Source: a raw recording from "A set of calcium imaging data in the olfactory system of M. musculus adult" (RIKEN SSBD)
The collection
In vivo two-photon GCaMP imaging of sensory neuron cell bodies, their axon terminals in glomeruli, and mitral/tufted cells, comparing activity during nasal airflow and during odors at several dilutions. This is one recording of many, not chosen for what it shows, and may be uneventful.

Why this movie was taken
One odor trial in a tracheotomized adult mouse under artificial sniffing (one cycle per 0.6 s, inferred). GCaMP3 reports calcium in olfactory bulb mitral/tufted cells (dendrites in glomeruli, inferred). Odor: octylamine 1:100 (inferred from a label) for 12 s; onset about 55 s is inferred, so offset would be about 67 s. Both panels show the same 481 x 24 µm strip, 0.66 µm per pixel. Top: fluorescence. Bottom: dF/F against the 48-53 s mean; black no change, red +30%, yellow +80%, white +150% or more, blue -25%, cyan -50%. 256 frames, 0.109 s apart, each averaging 3 scans, cover 48.0-75.9 s of 81 s. Blurred; no motion or bleaching correction, detector offset not subtracted, no stimulus or breathing trace.

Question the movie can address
Does fluorescence along the strip change around the odor period or with the sniff cycle, and if so where and when?

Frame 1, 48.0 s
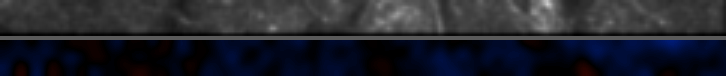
The mitral and tufted cells are at rest before the odor, their calcium close to the baseline mean. Most of the strip lies slightly below that mean, with a few small patches slightly above it. This could be a low point in sniff-driven activity, but noise or slight tissue movement would look similar, and one frame cannot separate them.

These are the bulb's output neurons. Each typically sends one apical dendrite into a single glomerulus, where axons of sensory neurons sharing one odorant receptor release glutamate onto its tuft, while local interneurons restrain both sides. GCaMP3 reports the calcium that enters as the dendrites depolarize. The two brightest textured patches are probably dendritic tufts in glomeruli, and the thin lines individual dendrites; their brightness mixes indicator expression with resting calcium, so it does not show that they are more active. The darker gaps may be vessels or unlabelled cells between glomeruli.

Tracheotomy separates nasal airflow from breathing, so the artificial sniff sets when air and odor reach the epithelium. Some sensory neurons also respond to airflow pressure, so glomeruli may pulse in clean air. Octylamine, an amine, should then test which glomeruli are excited, suppressed or unaffected, and whether odor alters that rhythm.

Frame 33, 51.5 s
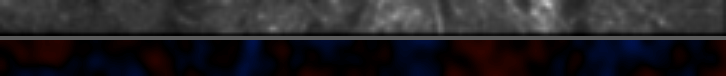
The mitral and tufted cells remain in their pre-odor state, and their calcium fluctuates patch by patch with no sustained change. The neuropil just past the brightest tuft, probably another glomerulus, stays about 5-10% below baseline until about 50.1 s, then rises briefly to about 10% above it at 51.0 s and is slightly below again by 51.5 s. The brightest tuft has its own transient, reaching about 10% at 49.6 s and gone by 50.0 s, while the neuropil past it is still low, so these are not one signal shared along the strip.

One possibility is a brief burst of spontaneous or airflow-driven glutamate release onto those dendrites, which would raise calcium in one glomerulus alone. A small focus shift could do the same, since the patch's bright spots also sharpen and fade. The early low outlasts several 0.6 s sniffs, so a sniff trough does not explain it. Later odor responses must exceed this resting variability.

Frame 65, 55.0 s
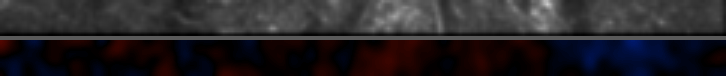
Just before the odor, one glomerulus' worth of mitral/tufted dendrites probably fires in short, separate bursts. The neuropil past the brightest tuft rises to about 10% above baseline at 52.1 s, is back near baseline by 52.5 s, rises again to about 8% at 52.7-52.8 s, and from 53.8 s lies about 10% low, partly recovering by 55.0 s. With the transient at 51.0 s, the bursts fall roughly two sniffs and then one sniff apart, so airflow-triggered release is possible, but three events are too few to show it. In bulb slices, external tufted cells burst and can synchronize a glomerulus' dendrites, which could also be happening here. The late low need not be inhibition, because the baseline average includes these bursts.

A fainter rhythm runs beside this. In the neuropil between the thin dendrite and the brightest tuft, calcium ripples by about 1-2% once per 0.6 s through the pre-odor period, while most other patches show none and the tissue does not move at that rate. Output neurons lock to the sniff rhythm without odor in other work [PMC7378796], so clean airflow is probably driving these dendrites.

The broad, weak rise in the large tuft at 55.0 s is within resting variability and cannot yet be called an odor response.

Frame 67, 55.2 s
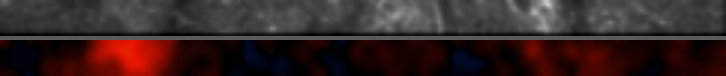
Octylamine has probably begun to drive one glomerulus. In a dim, previously quiet stretch of neuropil far from the bursting patch, mitral/tufted dendrites are near baseline at 55.0 s, clearly raised at 55.1 s and about 30% above baseline at 55.2 s. The raw fluorescence rises there too, while nearby structures hold their places, which argues against tissue movement. The active zone is about 55 µm across, the size of a small glomerulus, as expected if sensory axons sharing one receptor release glutamate together onto its dendrites. Its dim resting signal did not predict this responsiveness.

The timing fits odor onset, but that onset is itself inferred, so latency cannot be measured and a spontaneous burst remains possible until the response persists or repeats with sniffs.

The neuropil past the brightest tuft also moves from below to modestly above baseline, within its earlier variability. The large tuft stays only weakly raised, so activation is selective so far.

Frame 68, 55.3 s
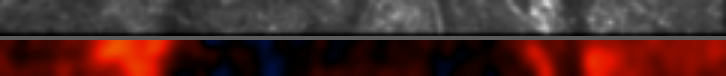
Octylamine is now probably recruiting further groups of mitral/tufted dendrites while the first response is still building. In the first glomerulus, calcium climbs from about 30% to roughly 40% above baseline, as expected if its sensory axons keep releasing glutamate onto the same dendrites. The neuropil past the brightest tuft, only weakly raised at 55.2 s, reaches about 30% within one frame, and a weaker rise continues to the end of the strip. A band through the brightest tuft rises to about 25%, with a quieter gap between them. The stretch on the outer flank of the first glomerulus also starts to rise, by about 5-13% and almost evenly along its length. A spreading front would leave a gradient, so this flank is probably a separate glomerulus starting slightly later.

The roughly 0.1-0.2 s lags could reflect weaker receptor affinity or slower recruitment by local circuits. However, the neuropil past the tuft also burst before the odor, so coincidence is possible there.

The large tuft stays about 3-5% above baseline, too little to separate from its resting variability. Activation remains selective.

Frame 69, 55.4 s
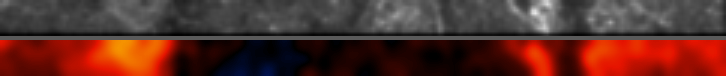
The odor-period response is strengthening within the mitral/tufted dendrites already active. In the first glomerulus, calcium climbs from roughly 40% to about 50-60% above baseline. The outer flank climbs as a plateau, from about 5-13% to 14-20% along most of its length, which again suggests a second glomerulus with its own sensory input rather than spread from its neighbor; the opposite edge of the first glomerulus stays sharp. Past the brightest tuft, the rise fills in between its early peak and the strip's end, from about 15-20% to 30% or slightly more. Calcium entry there probably still outpaces clearance, driven by sensory glutamate and perhaps by tufted-cell excitation, though slow GCaMP3 also smooths the climb.

The band through the brightest tuft strengthens too, to about 35%, with the quieter gap preserved, so a uniform brightening cannot explain the pattern. The large tuft stays only about 4% above baseline. Beside the first glomerulus, part of the middle stretch dips slightly below baseline; interneurons could be suppressing it, but the dip is within resting variability. One sniff has not yet passed since the first rise, so sniff-locking remains untested.

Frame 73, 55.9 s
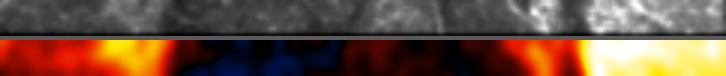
The mitral/tufted dendrites past the brightest tuft are now strongly recruited, probably by a second sniff of octylamine. Their calcium stays near 35-40% above baseline until 55.5 s, edges up at 55.7 s, roughly doubles by 55.8 s and reaches about 130-150% or more by 55.9 s. The bright spots and oblique dendrite brighten in place, so this is calcium entry rather than movement, and it far exceeds the pre-odor burst, making coincidence unlikely.

The first glomerulus also pauses near 60%, then climbs to about 70-80%, and the band through the brightest tuft rises late. These second steps come about 0.5-0.7 s after the first, matching one sniff cycle, though two steps do not establish a rhythm. The surge could reflect more odor reaching the epithelium, or tufted-cell excitation amplifying sensory input; GCaMP3's nonlinearity may exaggerate it.

The stretch beyond the first glomerulus stays slightly below baseline. That persistence makes lateral inhibition more plausible, but the dip is still small.

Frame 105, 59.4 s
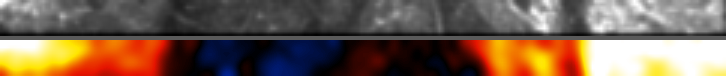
Mitral/tufted dendrites now follow different time courses during the odor, with a pulse on each sniff riding on top. The first glomerulus peaks at about 80-90% above baseline near 57.2 s, then sags to roughly 40-45% by 59.4 s, probably through sensory adaptation or interneuron inhibition of its terminals. Its outer flank does the opposite, climbing from about 30% to 120% by 58.6-59.2 s as fine bright spots emerge in the neuropil, as expected of a separate glomerulus with its own receptor.

The first glomerulus, the brightest tuft's core and the neuropil past it all surge about every 0.6 s, with peaks near 56.6, 57.2 and 57.9 s. Each artificial sniff therefore probably delivers a fresh packet of octylamine, and the dendrites partly clear calcium in between. The neuropil past the tuft exceeds the dF/F limit, but its raw fluorescence peaks near 57 s, at perhaps 170-190% above baseline, and is already lower by 59.4 s.

Beside the brightest tuft, a dim, curved-edged patch is recruited late, mostly between 56.4 and 58.2 s, to about 50-60%; slow octylamine buildup in the mucus or weaker receptor affinity could delay it. The large tuft is raised by only about 6%. The middle stretch sinks to about 4% below baseline as its neighbors activate, which favors lateral inhibition, though slow drift could contribute.

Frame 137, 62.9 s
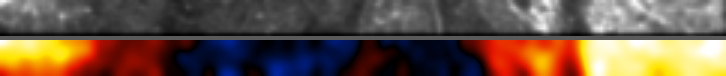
The responding mitral/tufted dendrites pulse on every sniff while their average response decays at different rates, with octylamine still present if the inferred offset of about 67 s is right. The first glomerulus rises and falls about every 0.6 s, with peaks shrinking from about 55% above baseline near 60.3-60.7 s to 30% at 62.6 s and troughs down to about 15% at 62.9 s. Its outer flank stays strongly active, mostly 85-115%, but crests roughly 0.1-0.2 s later in each sniff; the curved-edged patch crests later still. Mitral and tufted cells differ in inhalation-linked latency in other work, more than sensory input alone explains [PMC6597857], so these steady lags may reflect receptor affinity, odor travel or local circuits.

The brightest tuft's core keeps pulsing between about 60 and 85%, while the curved-edged patch beside it falls from about 60% to 30%. The neuropil past the tuft decays slowly but remains above 100%. Such unequal decay fits glomerulus-specific adaptation or inhibition better than uniform bleaching.

The middle stretch sits about 6% low. The large tuft's slight rise shrinks to 1-2%, and the neuropil between it and the brightest tuft dips about 3% below baseline. Broader lateral inhibition could explain this; tissue shifts stay below 1 µm, but a small focus change is not excluded.

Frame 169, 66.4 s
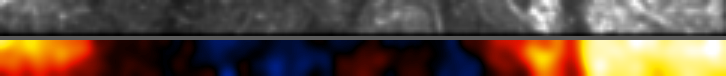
The first glomerulus' mitral/tufted dendrites still follow each sniff, but each pulse is smaller, so their response is nearly exhausted before octylamine ends at about 67 s. Their peaks fall from about 33% above baseline at 63.1 s to roughly 20% at 65.3 s and 12-13% at 66.1 s, and the troughs fall from about 20% to 5%. The outer flank also declines, to about 50-60% at its peaks, and keeps cresting 0.1-0.2 s after its neighbor. Persistent locking with a shrinking amplitude suggests that odor still arrives on every sniff, while receptor adaptation or presynaptic inhibition lets less glutamate through.

The brightest tuft does not share this decline. Its core swings from about 50% in sniff troughs to 75-80% at peaks, and those peaks grow slightly between 63.2 and 65.7 s, while the dim, curved-edged patch beside it fades from about 30% to 10-20%. The neuropil beyond decays slowly and pulses between about 105 and 135% by the end. Stronger sensory input or tufted-cell excitation could sustain these dendrites.

The middle stretch stays about 5% low, while the large tuft regains a rise of 2-4%, making steadily broadening inhibition or uniform bleaching less convincing there.

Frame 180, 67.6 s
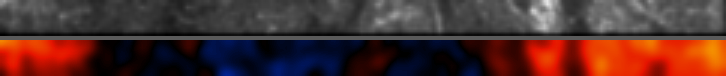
Octylamine's drive to the mitral/tufted dendrites is probably ending, and the most active glomeruli are shutting down together. The neuropil past the brightest tuft makes one more sniff pulse at 66.8 s and holds above 100% until about 67.0 s, then falls to roughly 50-60% by 67.5 s and 40-50% by 67.6 s, with no pulse where the next was due near 67.4 s. The brightest tuft's core and the outer flank also drop to about 35-45%, while their structures keep their places. A missed beat with a shared, abrupt decline fits loss of odor near the inferred 67 s offset better than the earlier glomerulus-by-glomerulus fading. GCaMP3 decays over a few tenths of a second, so the dendrites' input may have collapsed faster than the signal.

The first glomerulus takes part in that last pulse, rising from about 5% to 15-20% at 66.8 s, then returning to baseline. The outer flank is at a trough then and crests at 67.0 s, keeping the lag it has shown on earlier sniffs.

The large tuft's faint rise also ends, from about 4% at 67.0 s to 0-1%, so it may have carried a very weak odor response. The middle stretch stays slightly suppressed, without rebound so far; lingering inhibition or slow drift could explain that.

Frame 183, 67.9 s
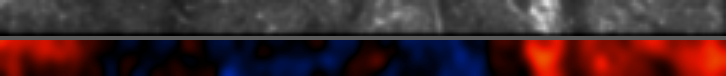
The mitral/tufted dendrites are clearing their odor-driven calcium, probably with little new sensory glutamate arriving. Past the brightest tuft, the neuropil falls smoothly from about 40-50% above baseline to roughly 20-25% in 0.3 s. That halving is close to GCaMP3's own decay, so the dendrites may already be quieter than the signal suggests. The outer flank also relaxes, from about 35% to 20-25%.

Recovery is uneven. Within that neuropil, a small area beside the oblique dendrite nears baseline, while a bright spot and the strip's end keep about 30-35%. These could be different dendrites, or residual drive fading at different rates. The brightest tuft's core barely falls, holding near 35-40%, so the joint shutdown I described has split. Lingering input or slower clearance could sustain it, but its earlier texture changes leave a focus shift possible.

The middle stretch stays slightly below baseline without rebound. Persistent inhibition could explain that, as could slow drift.

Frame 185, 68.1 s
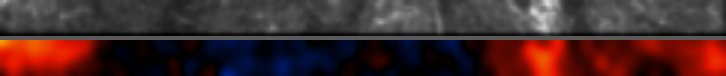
The outer-flank glomerulus is reactivated while the neuropil past the brightest tuft keeps clearing calcium, so some mitral/tufted dendrites probably still receive input after the inferred odor offset. The flank's calcium is patchy and largely unchanged, near 20-25% above baseline, until 68.0 s, then rises within one frame to about 35-50%. Fine bright spots strengthen there too. The curved-edged patch rises at the same moment, from near baseline to about 10%, and the neuropil between it and the thin dendrite recovers from a dip. GCaMP3 reports net new calcium entry here, so I was too broad in suggesting that little new glutamate was arriving everywhere.

Octylamine lingering in the mucus and reaching receptors on another sniff could drive this, as could airflow or a rebound burst; a small focus shift is less likely for patches so far apart. The flank last crested near 67.0 s, about two sniffs earlier, so the timing fits its odor-period rhythm. It showed no clear pulses in clean air before the odor, which favors residual odor there, whereas the neuropil beside the thin dendrite did ripple with airflow alone.

The neuropil past the brightest tuft fades to about 10-20%, except at the strip's end, and the tuft's core stays near 40%. The input is therefore shared by some glomeruli but not all. The middle stretch stays slightly low.

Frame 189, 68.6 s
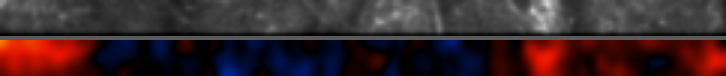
The outer-flank glomerulus completes a brief post-odor pulse, and its mitral/tufted dendrites begin clearing calcium again. Their signal climbs a little further, to about 45-55% above baseline at 68.2-68.4 s, then eases to roughly 30-40% by 68.6 s. A rise and partial fall within about 0.5 s fits one sniff carrying residual octylamine, although a single pulse cannot exclude a rebound burst. The fall is slower than the earlier shutdown, so some drive may continue.

Near the brightest tuft, the dim, curved-edged patch makes the same brief pulse, peaking near 15% at 68.2 s and returning almost to baseline by 68.6 s. Two separated patches cresting together point to a shared sniff rather than local bursting or focus change. The tuft's core relaxes from about 40% to 30%. The neuropil beyond is down to 5-15%, apart from the strip's end near 25-30%, with one small area slightly below baseline.

The middle stretch stays weakly low without rebound, still consistent with either lingering inhibition or drift.

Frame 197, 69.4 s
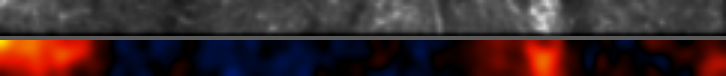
The outer-flank glomerulus is probably being driven again on successive sniffs, well after the inferred odor offset. Its dendrites rise from about 30-35% above baseline to 50-60% at 68.9 s, fall back to about 30% by 69.2 s, then climb again to about 45-50% by 69.4 s. With the 68.2-68.4 s pulse, these peaks lie about 0.6 s apart, one sniff cycle, so sniff-locking is now more convincing than an isolated rebound burst. The flank did not pulse detectably in clean air before the odor, so airflow alone is a poor explanation unless the odor sensitized it; octylamine lingering in the mucus is more likely. The middle stretch and first glomerulus show no such pulses, which argues against a breathing-related focus change.

The curved-edged patch follows the same rhythm weakly, reaching about 12% on both pulses and nearly baseline between them. The brightest tuft's core stays near 30% through the first pulse and joins the second, reaching about 45%. The first glomerulus' dendrites remain quiet, and the neuropil past the brightest tuft keeps settling toward baseline. The middle stretch stays slightly low without rebound.

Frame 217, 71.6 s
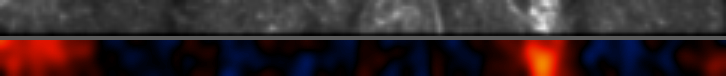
The outer-flank glomerulus pulses on every sniff more than 4 s after the inferred offset, so its mitral/tufted dendrites probably still receive sniff-driven glutamate. Its calcium crests at about 40-50% above baseline at 70.1, 70.7 and 71.3 s and falls to about 25-30% at 69.8, 70.4, 71.0 and 71.6 s. The pulses hardly shrink, so residual octylamine, if it drives them, clears slowly.

The curved-edged patch pulses with it, between about 5 and 15%, and the neuropil between that patch and the thin dendrite swings by about 4% either side of its mean. That neuropil rippled at the same rate before the odor, only more weakly, so here clean airflow contributes and the odor has probably left the response enlarged. The brightest tuft's core drifts up from about 40% to 50%, with weaker pulses that crest slightly before the flank's.

The neuropil past the tuft settles about 5% below baseline, perhaps because its bursts raised the reference. The middle stretch recovers from about 4% to 2% low, which fits waning inhibition better than progressive bleaching, though the change is small. The thin dendrite beside the large tuft gains a few percent, still within its resting variability.

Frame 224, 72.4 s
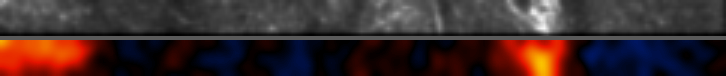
The outer-flank glomerulus is still driven once per sniff, about 5 s after the inferred odor offset. Its mitral/tufted dendrites climb from about 25-30% above baseline at 71.6 s to 40-50% at 71.9 s, relax to about 30% by 72.2 s, and return to 45% at 72.4 s, continuing the 0.6 s rhythm without a missed beat. Lingering octylamine remains the simplest source of the glutamate, since clean air alone did not make this glomerulus pulse before the odor.

The brightest tuft's core adds a slower change: it climbs from about 50% at 71.6 s to 60% with the flank's first pulse, and on to about 70-75% at 72.3 s while the flank is low. The side of the curved-edged patch nearest it rises too, to about 30%. Later-arriving input or a slow tufted-cell burst could explain this; the dendrites' stable positions make sideways movement unlikely.

The strip's end loses its residual signal, while the neuropil between stays slightly low, with no renewed drive there.

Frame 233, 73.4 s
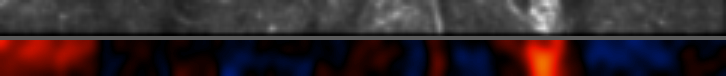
The outer-flank glomerulus goes through another probable sniff cycle, but its drive may now be weakening. Its mitral/tufted dendrites reach about 50% above baseline at 72.5 s, ease to 30-35% by 72.7-72.9 s, recover to only about 40% at 73.1-73.2 s, then drop to roughly 20% by 73.4 s. Peaks and lows again fall about 0.6 s apart. A smaller peak and a deeper low would fit residual octylamine clearing from the mucus, although one cycle is too few to show a trend.

The brightest tuft's core peaks near 75-80% at 72.5 s and falls with the flank to about 60%, but then drifts down to 50-55% without a clear second pulse. Its slow burst is probably subsiding, with weaker sniff modulation than the flank.

The thin dendrite beside the large tuft weakly gains 10-20%. Calcium entry could explain this, but so could a slight focus shift. The neuropil past the brightest tuft stays slightly low.

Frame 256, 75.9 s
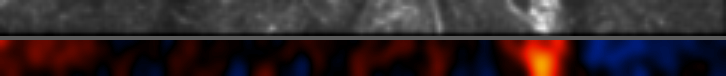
The outer-flank glomerulus is still modulated on every sniff, but its drive is probably waning nearly 9 s after the inferred odor offset. Its mitral/tufted dendrites crest at about 35-40% above baseline at 73.7 s, then near 30% at 74.3, 74.9 and 75.5 s, and their troughs deepen from about 20% to 10% by 75.9 s. The rhythm stays at one pulse per 0.6 s, so the sniffs continue unchanged while each delivers less. Shrinking peaks and deepening lows favor residual octylamine clearing over a constant airflow response, although adaptation could look similar.

The curved-edged patch keeps small pulses of 5-10% that return to baseline. The brightest tuft's core stops subsiding: it holds near 40-50%, then reaches about 60% as the flank falls. Prolonged tufted-cell activity or delayed input could sustain it, but focus drift remains possible.

The thin dendrite stays raised by about 10-15% and the large tuft by about 5%, while the neuropil past the brightest tuft remains 5-10% low, so neither uniform bleaching nor shared input explains the end state. The middle stretch is back within about 1-2% of baseline, so its suppression was temporary, which argues against bleaching or a lasting drift as its cause.

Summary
Each glomerulus passes glutamate from sensory axons sharing one receptor to mitral/tufted dendrites, while interneurons restrain both; GCaMP3 reports the dendrites' calcium. Before odor, the neuropil past the brightest tuft fired brief transients of about 10% (51.0, 52.1, 52.7 s), and neuropil beside the thin dendrite rippled by 1-2% with each sniff. Around inferred octylamine onset, the first glomerulus rose at 55.1 s. The neuropil past the brightest tuft and the outer flank, probably separate glomeruli, followed by 55.3 s; the past-tuft neuropil surged beyond 130% by 55.9 s on a second sniff. The first glomerulus peaked near 57.2 s and faded almost to baseline by 66.4 s, while its flank climbed until about 59 s. All responders pulsed once per 0.6 s. The past-tuft neuropil stayed above 100% until 67.0 s, then fell to 40-50% by 67.6 s, fitting odor offset. The flank kept pulsing from 68.1 s, weakening by 75.9 s, while the brightest tuft's core stayed active. The middle stretch dipped about 6% during odor and recovered; the large tuft barely responded.

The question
Yes to both parts. Calcium changes around the odor period: selected glomeruli rise from 55.1 s, remain unequally active (59.4-66.4 s), and the strongest response collapses at 67.0-67.6 s. Uniform bleaching cannot explain these separate time courses, and three other octylamine trials of this field show the same pattern, though stimulus times are inferred. Fluorescence also follows a 1.66 Hz rhythm, matching the inferred 0.6 s sniff, in every responding glomerulus during odor. Within each sniff the first glomerulus crests earliest, the past-tuft neuropil about 0.07 s later, the flank about 0.2 s later and the curved-edged patch last. Before odor, a clear rhythm appears only in the neuropil between the thin dendrite and the brightest tuft, including the curved-edged patch, with the same timing as its later pulses in all four trials. After odor it persists there, enlarged, and in the flank and the brightest tuft. Tissue shifts stay below 1 µm and silent stretches lack the rhythm, so movement does not explain it. Without a breathing trace, the link to sniffing remains an inference.

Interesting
1. The flank pulses on every sniff for nearly 9 s after inferred offset, while the past-tuft neuropil shuts down. It shows no clear pulses in clean air before odor, and its late pulses come about 0.1 s later in the sniff than during odor, as a weaker stimulus might produce. Residual octylamine on a high-affinity receptor is therefore more likely than airflow alone. I am sure of the persistence and fairly sure of the sniff-locking, less so of the cause. Recording odor concentration and sniffs, and stopping airflow after odor, would test it.

2. The brightest tuft's core rebuilds to about 70-75% at 72.5 s and remains near 60% at 75.9 s. Sustained post-odor activity recurs in the other three trials, so I am fairly confident it is neural, though its texture changes. Prolonged tufted-cell firing could sustain it; a calcium-insensitive reference label would test focus, and electrical recordings would test firing.

3. The first glomerulus fades during odor while its neighbor climbs, yet still follows each sniff. Receptor-specific adaptation or presynaptic inhibition could explain this. Imaging glutamate release alongside dendritic calcium, with GABA-B receptors blocked, would help distinguish them.

4. The middle stretch's dip begins with the odor, recovers by about 75 s and recurs in all four trials, so random drift or bleaching is unlikely. Lateral inhibition is plausible, but an odor-evoked blood-vessel or focus change could look alike; a reference label would separate them.

